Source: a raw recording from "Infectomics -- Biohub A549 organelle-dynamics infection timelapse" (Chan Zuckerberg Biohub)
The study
Live human lung adenocarcinoma cells (A549) carrying a fluorescent organelle reporter are imaged over time, with or without virus, on Mantis, a combined label-free and light-sheet microscope. With this marker, the archive lists 8 uninfected fields and 8 dengue fields (MOI 5).

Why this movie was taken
It is one of the dengue fields (well B2), part of a systematic collection for comparing organelles and cells with and without virus; nobody chose it for what it shows. Top: light-sheet fluorescence, green = TOMM20 (mitochondria). Bottom: label-free phase of the same field, one plane. The archive lists a magenta viral sensor, but this well shows only background there, so its cells appear to lack it; no channel reports which cells are infected. 125 frames, 10 min apart, 4 to 24.67 h after infection, if the archive's 'hours post perturbation' is the time of the first frame. 0.185 µm per pixel. Fluorescence is a projection that may not span the whole cell depth, shown at fixed contrast with gamma 0.7; the brightest parts can saturate. Bleaching, drift and focus are not corrected. Other fields of this well may show the same cells.

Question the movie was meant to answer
Do the mitochondria and the cells' overall appearance change over this period after dengue virus is added, and if so how, compared with uninfected fields?

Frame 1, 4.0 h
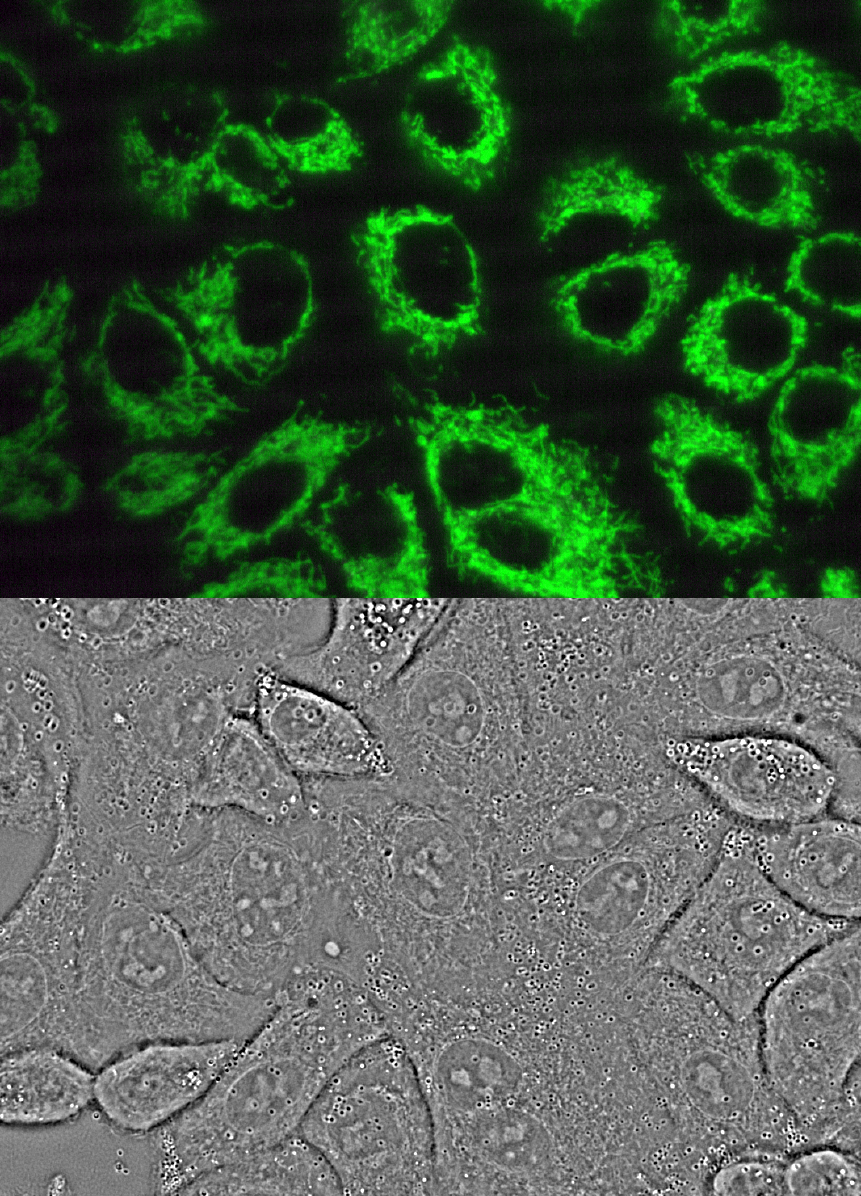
These A549 lung carcinoma cells carry a reporter of TOMM20, the outer-membrane receptor that helps bring nuclear-encoded proteins into mitochondria, so its signal outlines the mitochondrial network. That network is continually remodelled by fusion, fission and transport along microtubules. In other work, dengue enters by endocytosis and copies its RNA on remodelled ER membranes; its proteins have been reported both to elongate mitochondria, by restraining the fission factor DRP1, and to fragment them, by cleaving mitofusins. The outer membrane also carries MAVS, which relays RNA sensing to interferon, so mitochondrial shape could bear on both metabolism and defence.

At 4 h the cells look healthy. Their mitochondria crowd around the nuclei, often more heavily on one side, and fray outward into separate thin tubules, leaving the thin outer cytoplasm nearly empty. Phase shows a nearly confluent sheet of flat cells with smooth nuclei and prominent nucleoli, alongside a few narrower, thicker cells with sharp edges. Small refractile granules, probably lipid droplets or other vesicles, vary from cell to cell. Two nuclei share one mitochondrial mass, probably in a binucleate cell. No damage is evident, as expected if infection is still in its early stages, but nothing here identifies which cells are infected.

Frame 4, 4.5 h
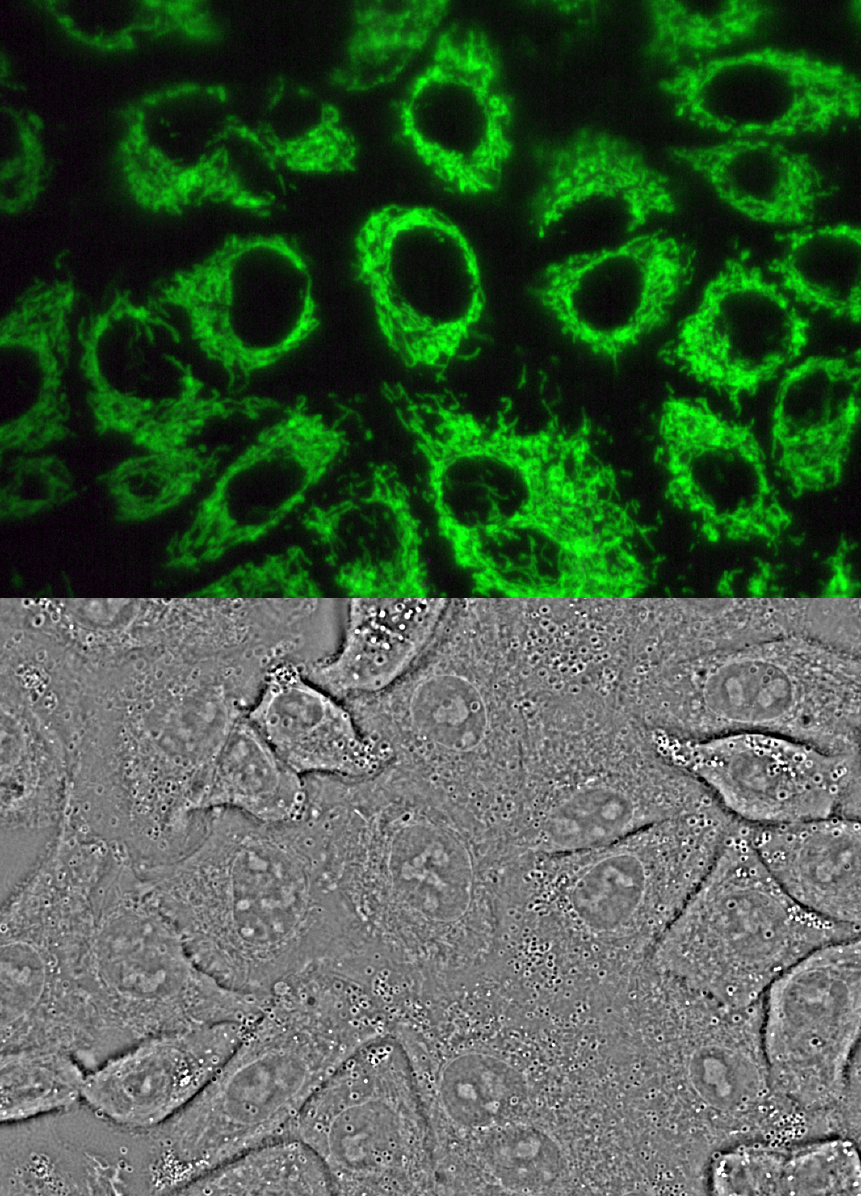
The mitochondrial network stays tubular and clustered around the nuclei over this half hour, with no sign of wholesale fragmentation or collapse. In the binucleate cell, loose tubules now fray further into the thin cytoplasm and cross the nuclear outlines. Neighbouring cells dim and then sharpen over the same period, so this is better explained by the light sheet sampling a different depth, probably including mitochondria above or below the nuclei, than by new mitochondria or faster outward transport. Individual tubules do rearrange between frames, as expected from ordinary motility, but 10 min sampling cannot separate fusion from fission.

The cells themselves keep remodelling their edges. One of the two thick cells touching at a narrow point beside the cell-free gap has lengthened and flattened, consistent with spreading, and a sharper boundary has formed between two flat neighbours, probably where one margin thickens or overlaps the other. Nuclei and nucleoli remain intact, so nothing yet points to a dengue effect.

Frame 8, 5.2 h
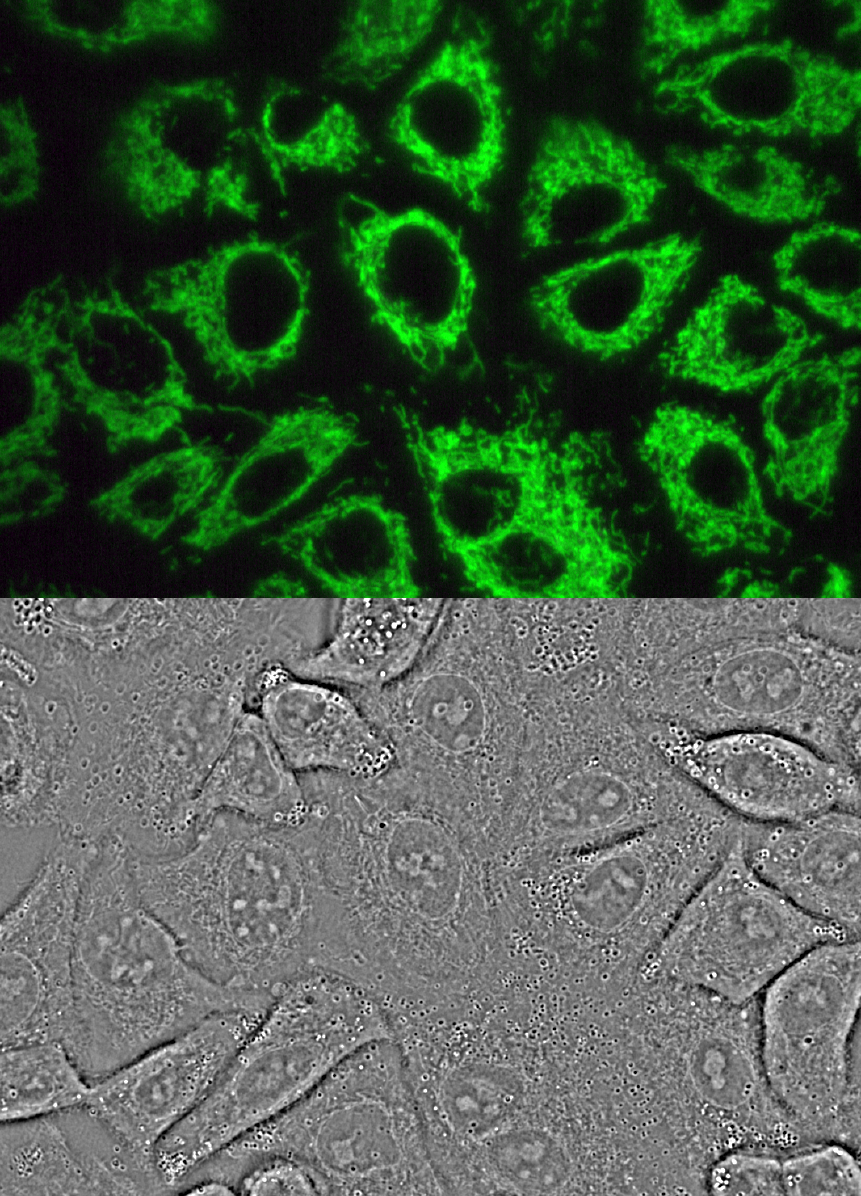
Cell shape changes more than mitochondrial shape over this interval. At the bottom edge, a flat cell pulls in and rounds up within about 20 min, then two small rounded bodies sit side by side in its place. That timing fits mitosis, with the cell loosening its adhesions, rounding and dividing, but the field edge hides most of it and no chromosomes were seen, so division is only probable. If so, cycling continues in at least some cells, whose infection status is unknown.

Elsewhere, the spindle-shaped cell at lower left gains thicker, sharper margins on both sides, and a polygonal cell in the right-hand group does so more mildly. Their mitochondria take on the cells' elongated or angular outlines, as expected if actomyosin tension at cell borders reshapes the cytoplasm that holds them.

The networks remain tubular and perinuclear. Tubules in the thin cytoplasm above the binucleate cell come and go, which fits motility plus changing depth rather than lasting fragmentation.

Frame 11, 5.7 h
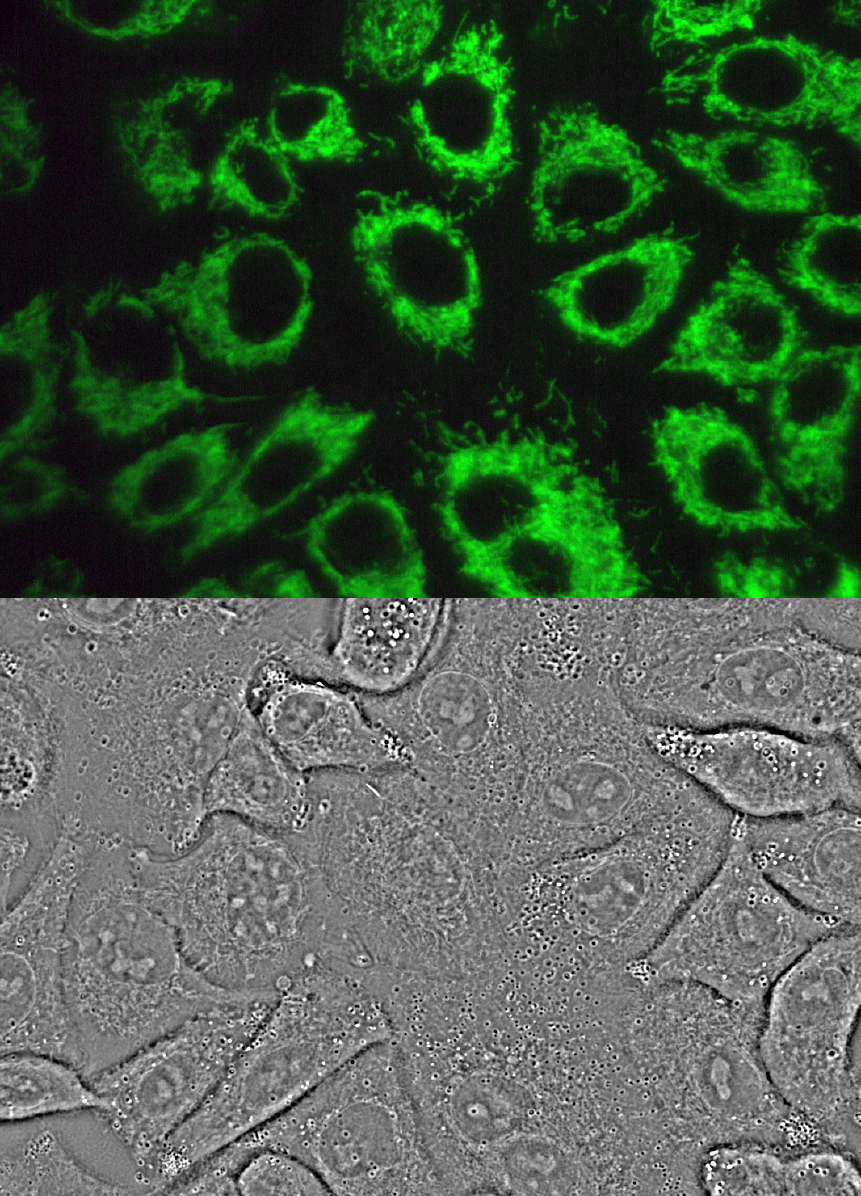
Two cells near the top of the field remodel most. The granule-filled thick cell withdraws its tapered extension within about 10 min, then draws into a compact, steep-edged body, probably through actomyosin contraction after its trailing adhesions release. Ordinary migration or early mitotic rounding could both explain this; no blebbing or breakup suggests death. The small triangular cell below it goes from showing a patch of TOMM20 to a complete mitochondrial ring around its nucleus. Its mitochondria more likely moved into the sampled depth as the cell changed height than formed anew.

In the large central cell, the nuclear rim and nucleoli fade in phase by 5.7 h while its neighbours' nuclei stay sharp, and the longest peripheral tubules disappear from view. A loss of contrast confined to one nucleus fits late prophase better than a focus change. Mitochondria still surround an empty nuclear region, so the envelope has probably not yet opened.

Elsewhere, tubules remain recognisable where focus is sharp; the smoother masses at 5.7 h reflect blur, not clear swelling or fusion. At the bottom edge only one of the two bodies is clearly in view by 5.5 h, broader than before, as expected if daughters are re-spreading across the field edge. Division there stays probable but unproven.

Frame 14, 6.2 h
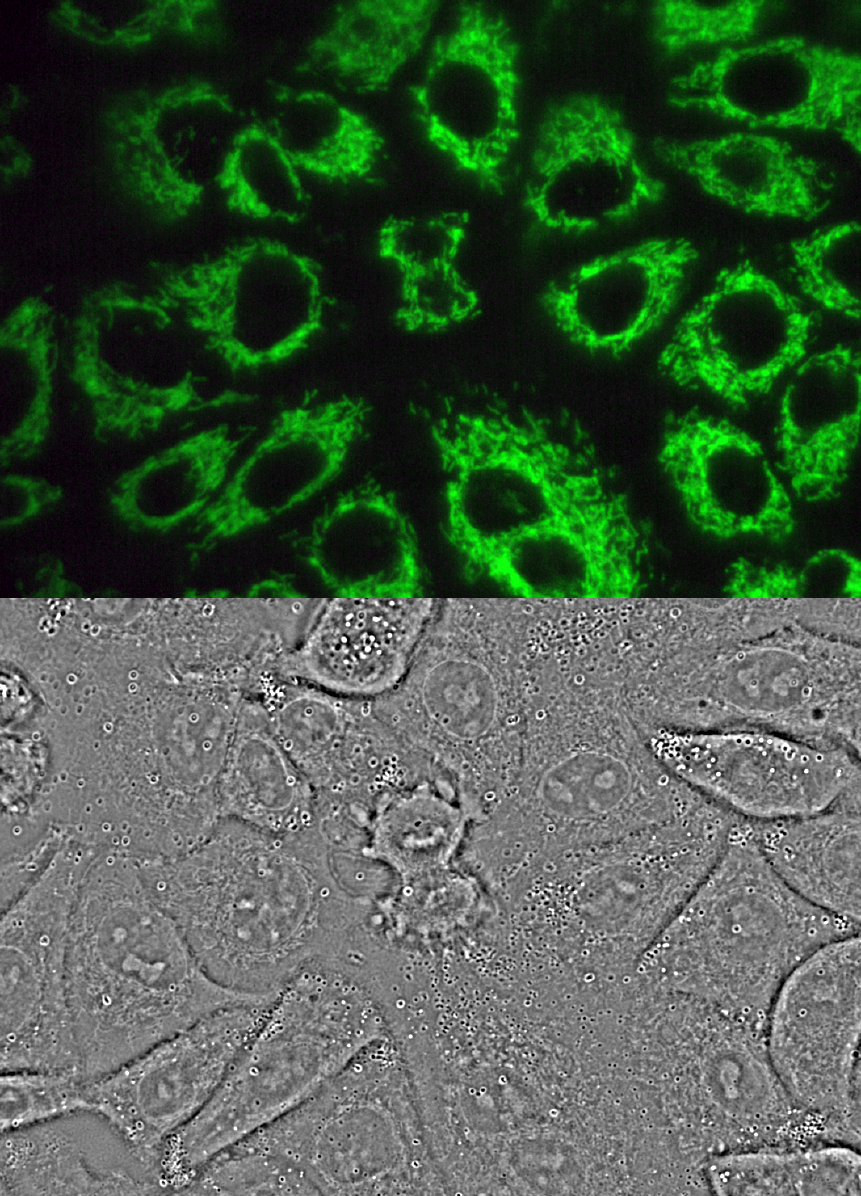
The large central cell goes through mitosis in about 30 min, as its fading nuclear rim and nucleoli at 5.7 h had suggested. By 5.8 h it has rounded, leaving retraction fibres anchored to its former footprint, and mitochondria reach into the former nuclear area, which suggests the nuclear envelope has broken down. At 6.0 h short mitochondria ring a clear centre, probably occupied by spindle and chromosomes. In other dividing cells, CDK1 activates DRP1 to shorten mitochondria for partitioning, so this brief fragmentation need not be viral. By 6.2 h a furrow pinches the cell while both halves bleb, as expected from cortical actomyosin, and each inherits mitochondria.

A cell at the left edge also rounds up and becomes two bodies, probably another division. Near the top, the two small thick cells lose their steep margins and flatten. Non-dividing cells keep tubular perinuclear networks, so there is still no clear dengue effect.

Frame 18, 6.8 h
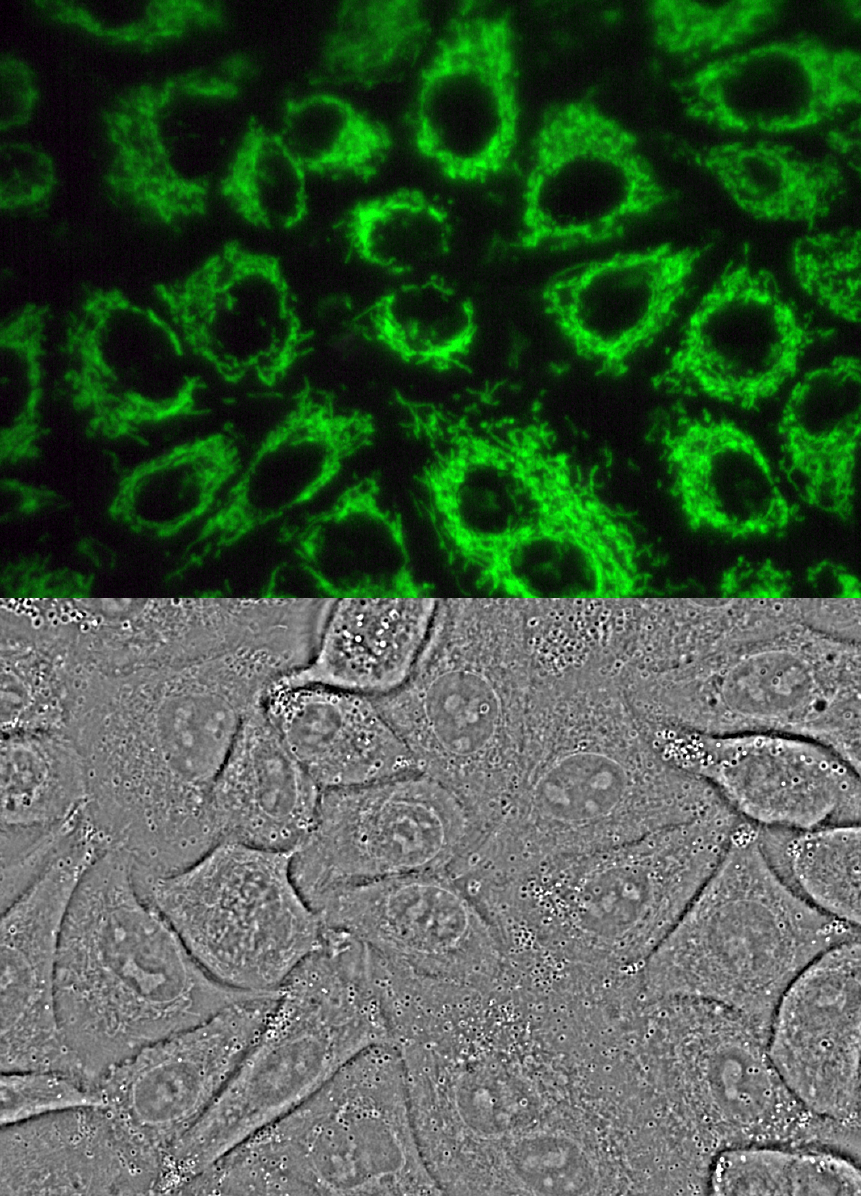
The central cell completes its division and its daughters begin rebuilding interphase architecture. They separate and stop blebbing by 6.3 h, then flatten. By 6.8 h each has a distinct nucleus with several irregular nucleolus-like bodies, as expected once nuclear envelopes reform and rRNA transcription resumes. TOMM20-labelled mitochondria wrap around the new nuclei but gather mainly on the sides facing away from the division plane, perhaps following microtubules from the former spindle poles. Short pieces gradually give way to some longer tubules, consistent with fusion resuming as CDK1 activity falls.

At the left edge, the two rounded bodies have also flattened, each with a mitochondrial ring, which strengthens the case for division there.

The polygonal cell left of the daughters may be next. By 6.8 h its edges draw inward and steepen, its nucleoli become indistinct, and mitochondria encroach on its nuclear area, much as in the central cell before rounding. Late prophase or early prometaphase is probable. Non-dividing networks remain tubular, so cycling still explains the main changes better than dengue does.

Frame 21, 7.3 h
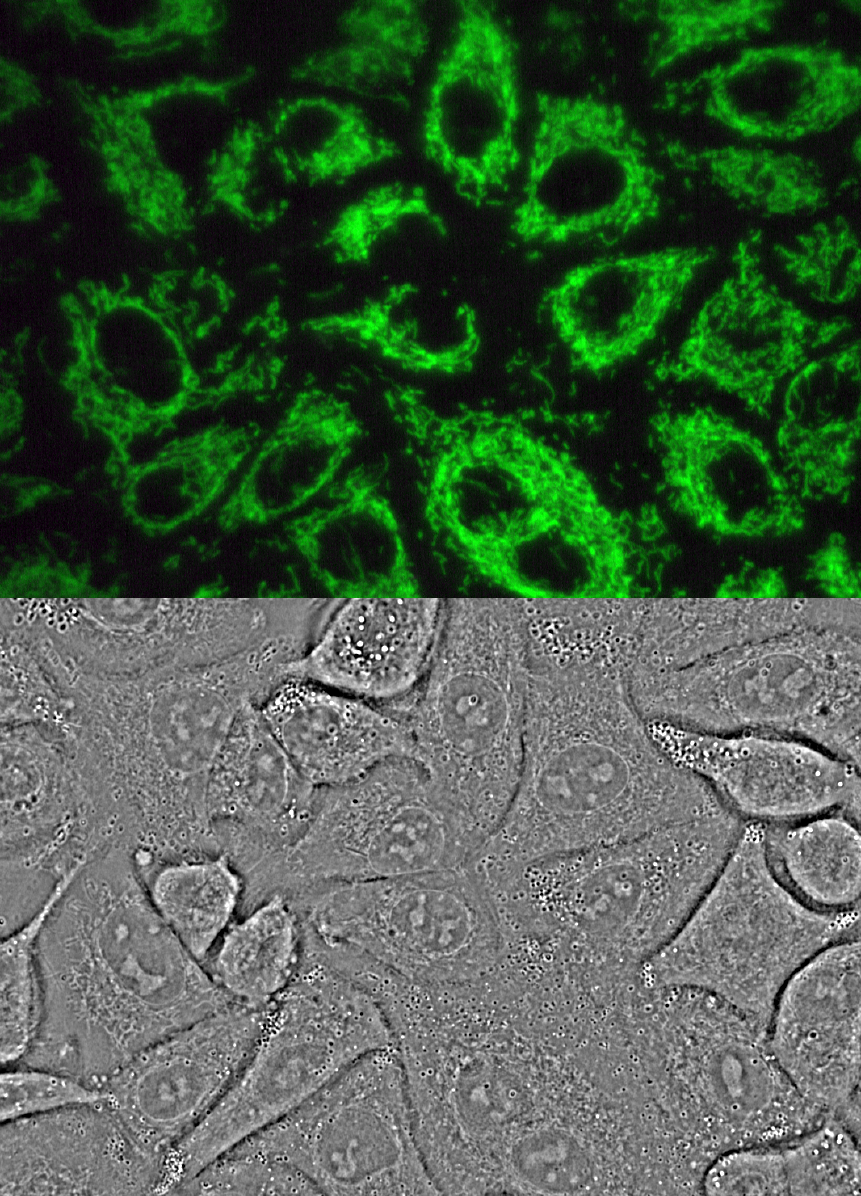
The polygonal cell beside the earlier daughters now divides, confirming that it was entering mitosis at 6.8 h. It is fully round by 7.0 h, stays round at 7.2 h, and by 7.3 h has become two compact bodies, each associated with TOMM20-labelled mitochondria. Its mitochondria are short and scattered around and across the round cell, as in the first division. Their dimness probably reflects a taller cell only partly sampled by the light sheet, not lost mitochondria.

The earlier daughters continue to mature: their nucleoli look more distinct, and their mitochondria gather into one-sided caps. The lower daughter sends a tapered bundle toward the dividing cell, probably along microtubules as it spreads and polarises.

In the right-hand group, the polygonal cell may follow: its edges steepen, its nucleoli fade, and mitochondria cross its nuclear area, suggesting prophase or prometaphase. Its neighbour at the edge also rounds up.

Non-dividing networks remain tubular once focus returns after 7.2 h, so a dengue effect is still not evident.

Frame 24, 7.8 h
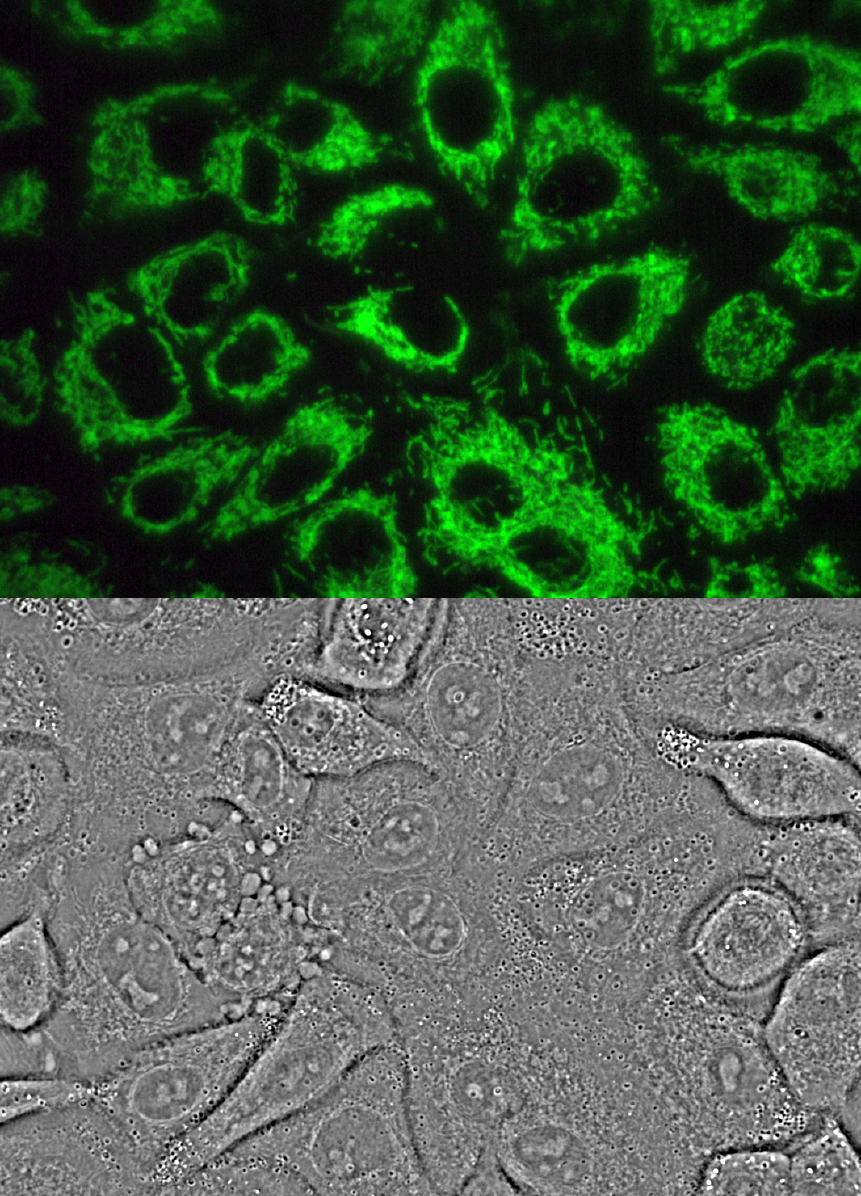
The cell in the right-hand group enters mitosis, as its fading nucleoli had suggested. By 7.5 h it has contracted to a square held at four corners, probably its last strong adhesions, and by 7.7 h it is round. Its mitochondria become short and spread across the former nuclear area, consistent with nuclear envelope breakdown and mitotic fission. It has not cleaved by 7.8 h, so it is probably in prometaphase or metaphase.

The daughters of the second division flatten by 7.5 h and regain nuclei with many small nucleoli, ringed by mitochondria. Blebs remain abundant around and between them at 7.8 h, outlasting the first pair's. Slower cortical re-attachment to the membrane may explain this; the spreading and re-formed nuclei argue against apoptosis.

The rounded neighbour at the right edge flattens again, perhaps after dividing out of view. At the left edge, a cell withdraws its long process and rounds within 10 min, possibly also for mitosis. Interphase networks stay tubular, without a clear dengue effect.

